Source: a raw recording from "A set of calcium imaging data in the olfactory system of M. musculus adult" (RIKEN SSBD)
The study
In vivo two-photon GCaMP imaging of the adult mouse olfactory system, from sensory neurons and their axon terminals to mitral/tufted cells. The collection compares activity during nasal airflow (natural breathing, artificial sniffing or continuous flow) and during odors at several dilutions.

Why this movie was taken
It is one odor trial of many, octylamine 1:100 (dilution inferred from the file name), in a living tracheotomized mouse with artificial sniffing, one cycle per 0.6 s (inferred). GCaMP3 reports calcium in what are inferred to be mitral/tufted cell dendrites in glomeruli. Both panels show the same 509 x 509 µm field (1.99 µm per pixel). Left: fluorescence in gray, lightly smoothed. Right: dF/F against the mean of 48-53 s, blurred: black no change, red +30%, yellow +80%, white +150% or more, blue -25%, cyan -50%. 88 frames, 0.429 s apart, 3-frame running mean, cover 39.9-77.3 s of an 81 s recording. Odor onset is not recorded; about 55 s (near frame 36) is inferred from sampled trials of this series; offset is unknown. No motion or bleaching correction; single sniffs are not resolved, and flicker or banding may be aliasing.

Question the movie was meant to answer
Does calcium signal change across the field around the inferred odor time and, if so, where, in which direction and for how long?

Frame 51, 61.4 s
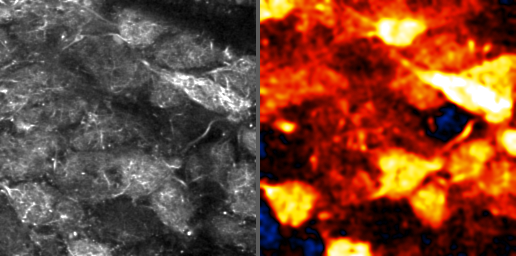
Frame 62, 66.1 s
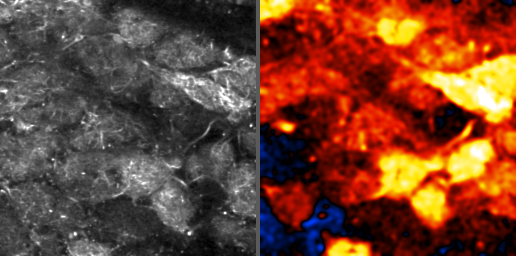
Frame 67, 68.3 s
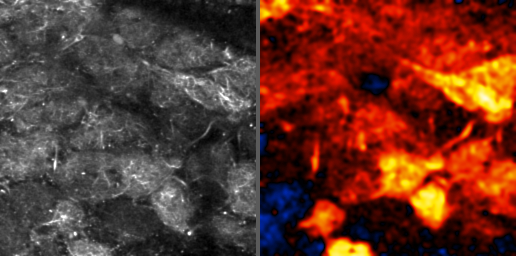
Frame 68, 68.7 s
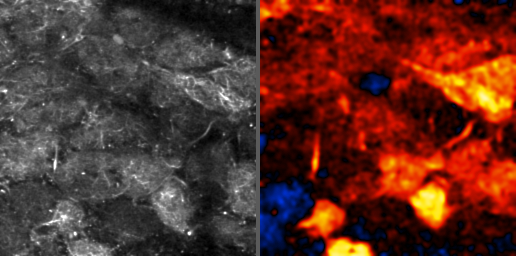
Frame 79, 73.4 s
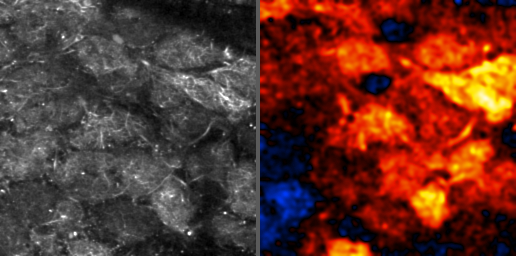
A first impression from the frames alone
A thin process repeats both bursts of a distant small glomerulus. Seen: the process is bright at 58.0-60.1 s, faint in between, bright again at 68.3-71.7 s, and almost gone by 73.0 s. Both episodes match the small glomerulus, although the tissue around the process is near or below rest. Inference: it may be a dendrite or axon of a cell driven by that glomerulus, so the field would contain a traceable input-to-process pair. A separate cell with the same receptor drive is also possible. A stationary process changing twice in step with one remote tuft is hard to explain by movement.

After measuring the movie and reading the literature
A thin neuron process copies one small glomerulus
In three of three odor trials, in one field of one mouse, a single thin nerve-cell process brightens and dims in step with one small glomerulus beyond a dark 34-micrometre gap, so the two probably belong to the same cell or the same group of cells, although no physical link was seen.

The tests that would settle the link cannot be run here: there is no z-stack, dye fill, other odor or stimulation, and the search for a connecting signal came out negative. Along the projected path across the 34 µm gap there is no bump, only a smooth gradient. Continuity and direction of drive are therefore untested.

What is seen: one thin process, about 100 µm long, brightens at about 57-64 s and 68-74 s, as does one small glomerulus below it. This holds in 3 of 3 octylamine trials of one field (r 0.98, 0.95, 0.95), and no patch among 928 elsewhere exceeds 0.69. In trial 7 the glomerulus's first response is late and sustained, and so is that of the process. The difference between any two trials in the process matches the difference in the glomerulus in 3 of 3 pairs (0.93, 0.93, 0.88; best elsewhere 0.77). The large switch is a single trial, since trials 8 and 9 are alike.

Could processing have made it? The 3-frame running mean raises correlations in general but cannot pair two separate places; taking every third frame leaves 0.94-0.99 and first differences leave 0.80-0.94. Few pixels clip, and none in the upper process. Single-plane imaging can hide a connecting stretch, so it could create the apparent gap. Drift is negligible.

Against a perfect copy: peaks and slopes differ, one onset lags by 0.4 s, the upper process follows less well in trial 7 (0.81), and the left flank shares some of the off burst. Before the odor, the glomerulus is the best match in only 1 of 3 trials.

The best reading, an inference, is that the process is a member of this glomerulus's module (about 90%), probably a dendrite or cell whose tuft lies there (about 65%). Its axis points at the glomerulus edge, and a visibly attached stalk follows the glomerulus no better. A separate cell of the same module is the main rival. 'Distant' and 'driven by' in the original are too strong.

This is ordinary biology. The nearest paper opened, PMC3578271, assigns juxtaglomerular cells to parent glomeruli by response. What remains new is small: one process whose match also tracks trial-to-trial changes. The dataset record does not mention it, and the source paper could not be read.

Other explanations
1. Separate cell of the same module (juxtaglomerular or sister cell), not continuous with the imaged tuft: about 25%. For: dark gap, slopes and onsets not identical; module-level similarity is known. Against: axis points at the glomerulus edge (x=51 at y=200).
2. Different glomerulus outside the plane or field with the same course: about 4%. Against: must share all three trial-difference patterns.
3. Adjacent bright region: about 3%. For: off-window r 0.62, 0.48, 0.72. Against: overall r 0.26-0.44; trial-difference r 0.28, 0.01, -0.07.
4. Light bleed, movement or focus: about 2%. For: left flank shares part of the off burst. Against: overall flank r -0.23 to 0.38, drift <=0.05 px in main, neighbors change differently.
5. Chance: about 1%; 928 patches never reach it.

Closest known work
Nearest opened: PMC3578271 (passages). Juxtaglomerular cells share the response of a 'parent' glomerulus, about 80% within 20 µm of its border; OFF cells exist. Same: assigning a cellular element to one glomerulus by shared response. Different: cell bodies, not a 100 µm process. Left as new: one process whose match also follows trial-to-trial changes of a single glomerulus, a small extension.
PMC6397951 (passages): calcium time course of juxtaglomerular cells is set mainly by the associated glomerulus. Same logic, other cells.
PMC5890244 (passages): sister mitral/tufted cells of one glomerulus respond diversely to most ligands; spiking, so an indirect comparison.
PMC4219419 (passages): same-module mitral cells can differ; nearby glomerular interneurons correlate at 0.76. Somata only.
PMC2727791 (abstract only): an apical dendrite enters a single glomerulus, the expected anatomy.

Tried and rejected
Drift (between-trial offsets up to 0.7 px corrected). Other sources: bright region, flanks, other glomeruli, 928 patches. Running mean: tested by decimation and differencing; match holds. Clipping: 3.7% of lower-process and 0.8% of glomerulus pixels in main, at most 0.05% elsewhere, none in the upper process. Bridge across the gap: not found. Pre-odor activity as independent proof: passes in 1 of 3 trials only, rejected as general support. Lag: peak at zero frames in 3 of 3 trials, but half-rise offsets are 0 to 0.4 s, so direction is unresolved. Attached stalk as positive control.

